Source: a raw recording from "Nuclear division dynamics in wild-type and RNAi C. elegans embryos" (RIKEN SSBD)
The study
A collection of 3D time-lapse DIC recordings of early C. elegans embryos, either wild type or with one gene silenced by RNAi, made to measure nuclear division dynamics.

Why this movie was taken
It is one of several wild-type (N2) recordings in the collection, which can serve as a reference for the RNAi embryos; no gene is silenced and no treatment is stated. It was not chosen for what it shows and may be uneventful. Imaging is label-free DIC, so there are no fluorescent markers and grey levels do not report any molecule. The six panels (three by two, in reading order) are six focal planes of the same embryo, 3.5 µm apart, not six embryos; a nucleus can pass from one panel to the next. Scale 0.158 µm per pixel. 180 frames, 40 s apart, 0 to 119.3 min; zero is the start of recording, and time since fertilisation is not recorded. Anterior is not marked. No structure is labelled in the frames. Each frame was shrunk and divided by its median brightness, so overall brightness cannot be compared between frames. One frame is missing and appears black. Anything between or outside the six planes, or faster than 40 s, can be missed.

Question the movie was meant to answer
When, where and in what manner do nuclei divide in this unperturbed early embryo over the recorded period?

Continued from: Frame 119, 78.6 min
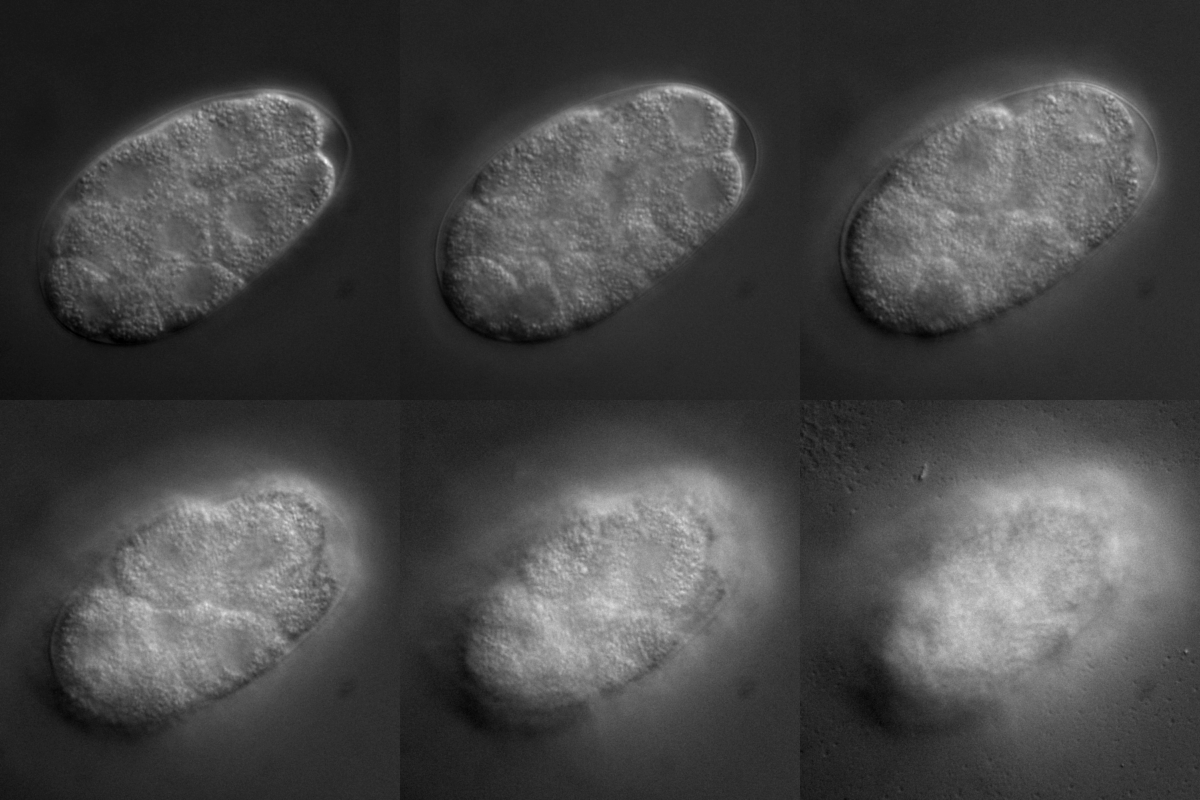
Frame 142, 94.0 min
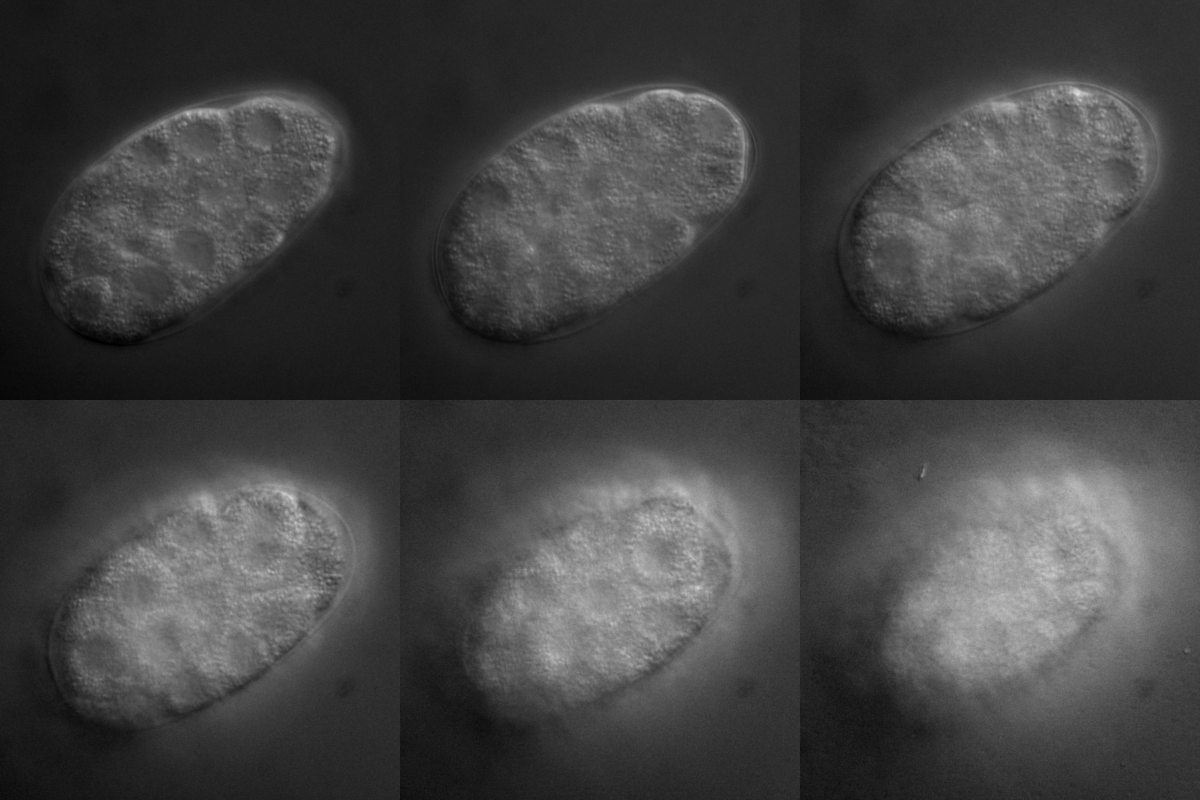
The AB lineage completes another near-synchronous division, then spends most of the interval in interphase. Its broad clearings break up by about 80 min as new borders and surface notches appear, about 18 min after the previous AB round. This supports the mitotic entry I suspected and shows the cycle lengthening slightly. By 84.0–86.6 min more numerous, round nuclei have re-formed across several planes, and many remain distinct at 94.0 min. Eight AB cells have probably become sixteen, in an embryo of roughly 24–26 cells, though I cannot count all of them.

The endomesodermal cells keep their own clock. MSa, MSp and Ea hold round nuclei in the shallowest plane straight through the AB division, and Ep's lies just below. The MS pair lose their outlines by about 90.7 min and the neighbouring surface becomes notched by 92, so they probably divide about 22 min after MS did.

P3 elongates at 79.3–80.0 min and a smaller, rounder cell is left at the extreme posterior by 81, so P3 has probably divided into D and P4, although I cannot identify both daughters. The large deep posterior nuclei probably belong to C's daughters. Ea and Ep are sharp in the shallowest plane at 94.0 min. They normally begin gastrulation at about this stage, but they have not visibly moved inward.

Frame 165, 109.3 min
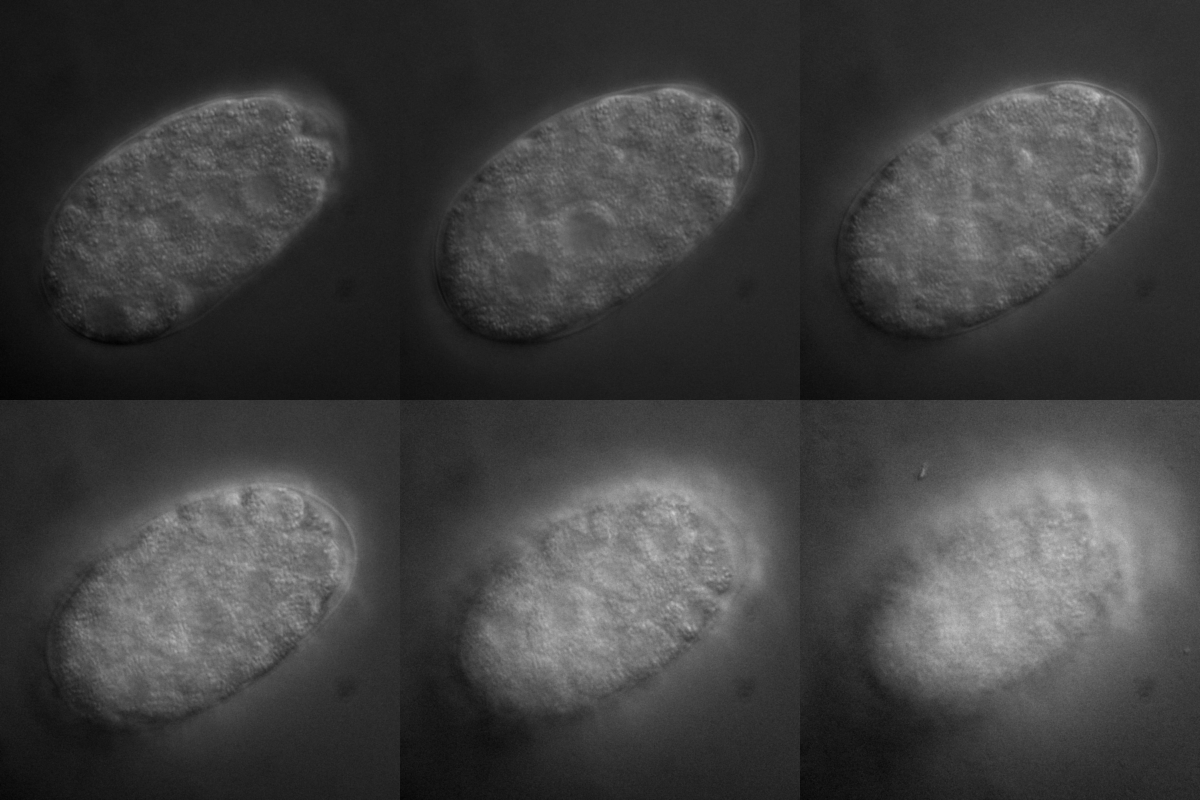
The AB lineage stays in interphase for about ten minutes, then enters another near-synchronous division as the probable gut precursors move inward. Its round nuclei remain distinct through 101.3 min and many persist at 104.0 min. By 106.6 min most have lost their outlines and notches open between surface cells. By 109.3 min the anterior and dorsal margins are scalloped into smaller cells, probably taking sixteen AB cells toward thirty-two. The gap of about 27 min since the last round, against about 18 min before, shows the AB cycle slowing; elsewhere this is linked to lengthening S phase. The deep posterior cells, probably C's daughters, divide separately: a large nucleus fades by 99 min and a new border appears by 100–101 min.

Two large, round nuclei stay sharp throughout and out of phase with AB. They can be followed from Ea and Ep, clearest in the shallowest plane at 94.0 min, to the second plane by 107–109 min, about 3.5 µm inward, while neighbouring posterior and anterior nuclei remain shallow. A recess also opens at the nearby surface from about 104.7 min. This fits gastrulation, in which Ea and Ep normally internalise from the ventral side, beginning at the 26-cell stage with apical actomyosin (PMC3583717). Membranes and myosin are not visible, so full internalisation is inferred.

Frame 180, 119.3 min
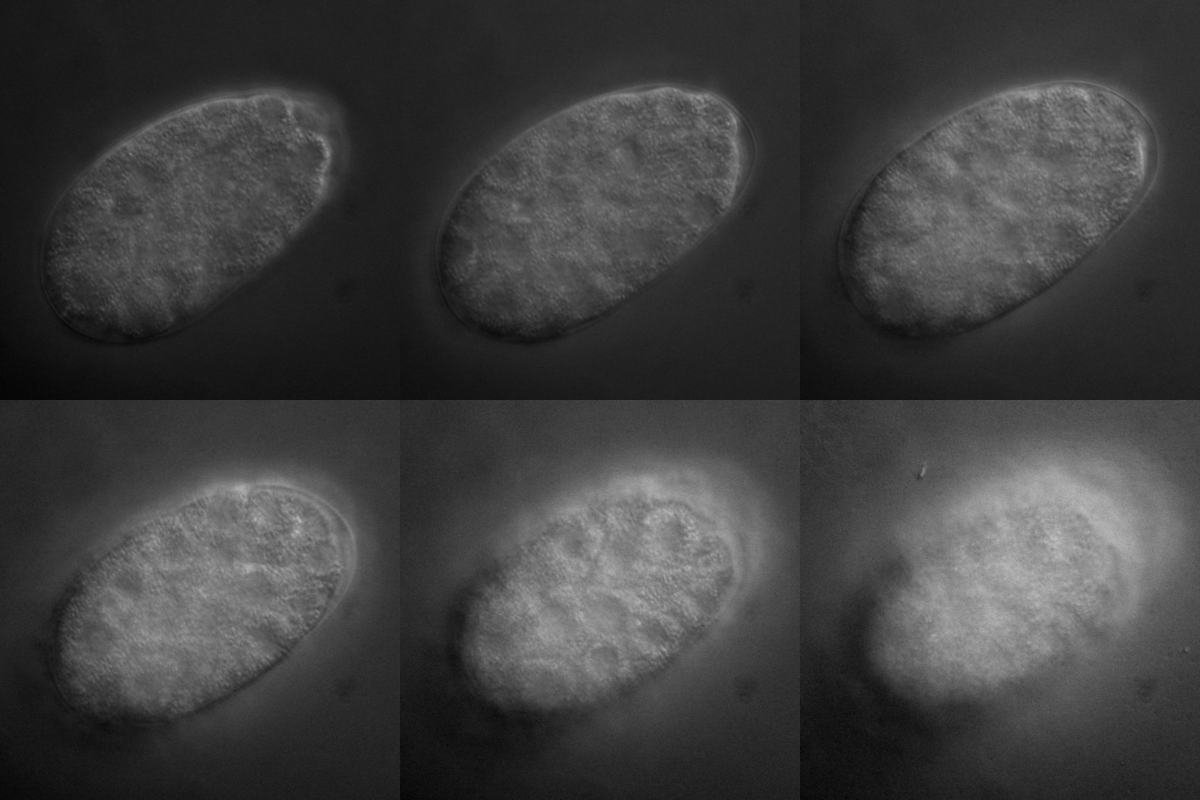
The AB lineage completes the round under way at 109.3 min and returns to interphase, while the two slower interior cells probably enter mitosis. By 119.3 min several rounded, granule-rimmed nuclear clearings occupy the fifth plane, where none was distinct at 109.3 min, and the surface cells spread against their neighbours, although the anterior end still looks notched. Known timing predicts thirty-two AB cells in an embryo of over forty, but I cannot count them.

The paired interior nuclei, probably Ea and Ep, stay recognisable at 110.6 min and then fade within a few minutes of each other. Granules fill the anterior clearing at about 113–114.7 min. The posterior one softens into a broad, hazy patch by 114.0 and is no longer distinct by about 117 min. This suggests near-synchronous envelope breakdown, although movement between planes could hide the nuclei and I resolve no spindles or separated daughters. The interval of about 43 min since E divided near 70.7 min matches the 40–42 min cycle reported for Ea and Ep, which is about twice that of the MS daughters and depends partly on high WEE-1.1 (PMC4152275). This strongly supports, without proving, their identity and fits division following inward movement. The recording ends with division cycles desynchronised between lineages.

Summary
The embryo turns one polarised zygote into unequal daughters whose lineages run on different division clocks. Pseudocleavage is deep at 5.3 min and gone by 10 min. The pronuclei meet near the posterior and centre together by 12.7 min, and a spindle forms by 15.3 min. Cleavage by 18.0 min gives larger AB and smaller P1, an offset elsewhere traced to PAR polarity and stronger posterior cortical pulling. AB divides first (furrow starting at 31.3 min), then P1 (separated by 36.7 min). AB's spindle elongation coincides with a shift of one end past P1, setting up the dorsal side. AB-derived cells divide again near 46–48, 61–64, 79–82 and 105–110 min. Between rounds, nuclei re-form and swell, then lose their outlines as envelopes break down. EMS divides at about 50 min, P2 near 53–55, MS and E near 70, and C near 73–75. The MS daughters probably follow near 91–92 min. Ea and Ep shift inward between 94 and 109 min and lose their nuclei only at about 113–117 min. By 119.3 min many small cells, probably over forty, fill the shell, with lineages out of step.

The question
Partly answered. The first two divisions are clear: the zygote along the long axis, unequally (15.3–18.0 min), then AB before P1, with AB's furrow beginning at 31.3 min and complete by 34.0. The AB-daughter divisions are well supported, with spindles mostly through depth (46.7 min, sister cells by 55.3). EMS and E divide visibly along the long axis. P2 divides unequally and largely through depth. C's division is inferred from loss of its nuclear outline and a new border, MS's from a new border and two later nuclei, and P3's from a change in cell shape. Later AB rounds can be timed to within a few minutes as near-synchronous groups, but not cell by cell. The manner looks like ordinary open mitosis, but chromosomes are not seen, and crowding and blurred deep planes limit tracking.

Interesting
1. AB shifts past P1 within 40 s (31.3 min), and the ABa–ABp boundary later differs with depth (46.7 min). Spindle elongation in the shell, then chiral cortical torque, could cause these. The shifts are clear; their causes are inferred, and handedness needs the stack's depth direction. Test by removing the shell or partially depleting formin CYK-1, with cortical myosin imaged.

2. The intervals between successive AB-lineage rounds lengthen from about 15–16 min to 18 and then about 27 min. Longer S phase could be responsible, as replication or cell-cycle factors become limiting. I am fairly confident of the slowing, not its cause. Test with PCNA and histone reporters, altering CDC-25.1 or checkpoint activity.

3. Two nuclei followed from E's division (70.7 min) move about 3.5 µm inward between 94 and 109 min, persist while AB cells divide, and fade at about 113–117 min. They are probably Ea and Ep, dividing after ingression: the cycle of about 43 min fits the 40–42 min known for these cells (PMC4152275). Confidence is fairly high for their identity and moderate for full internalisation, since membranes are not seen. Test with an END-1 or END-3 lineage reporter, a membrane marker and finer depth sampling; losing wee-1.1 should shorten the cycle.

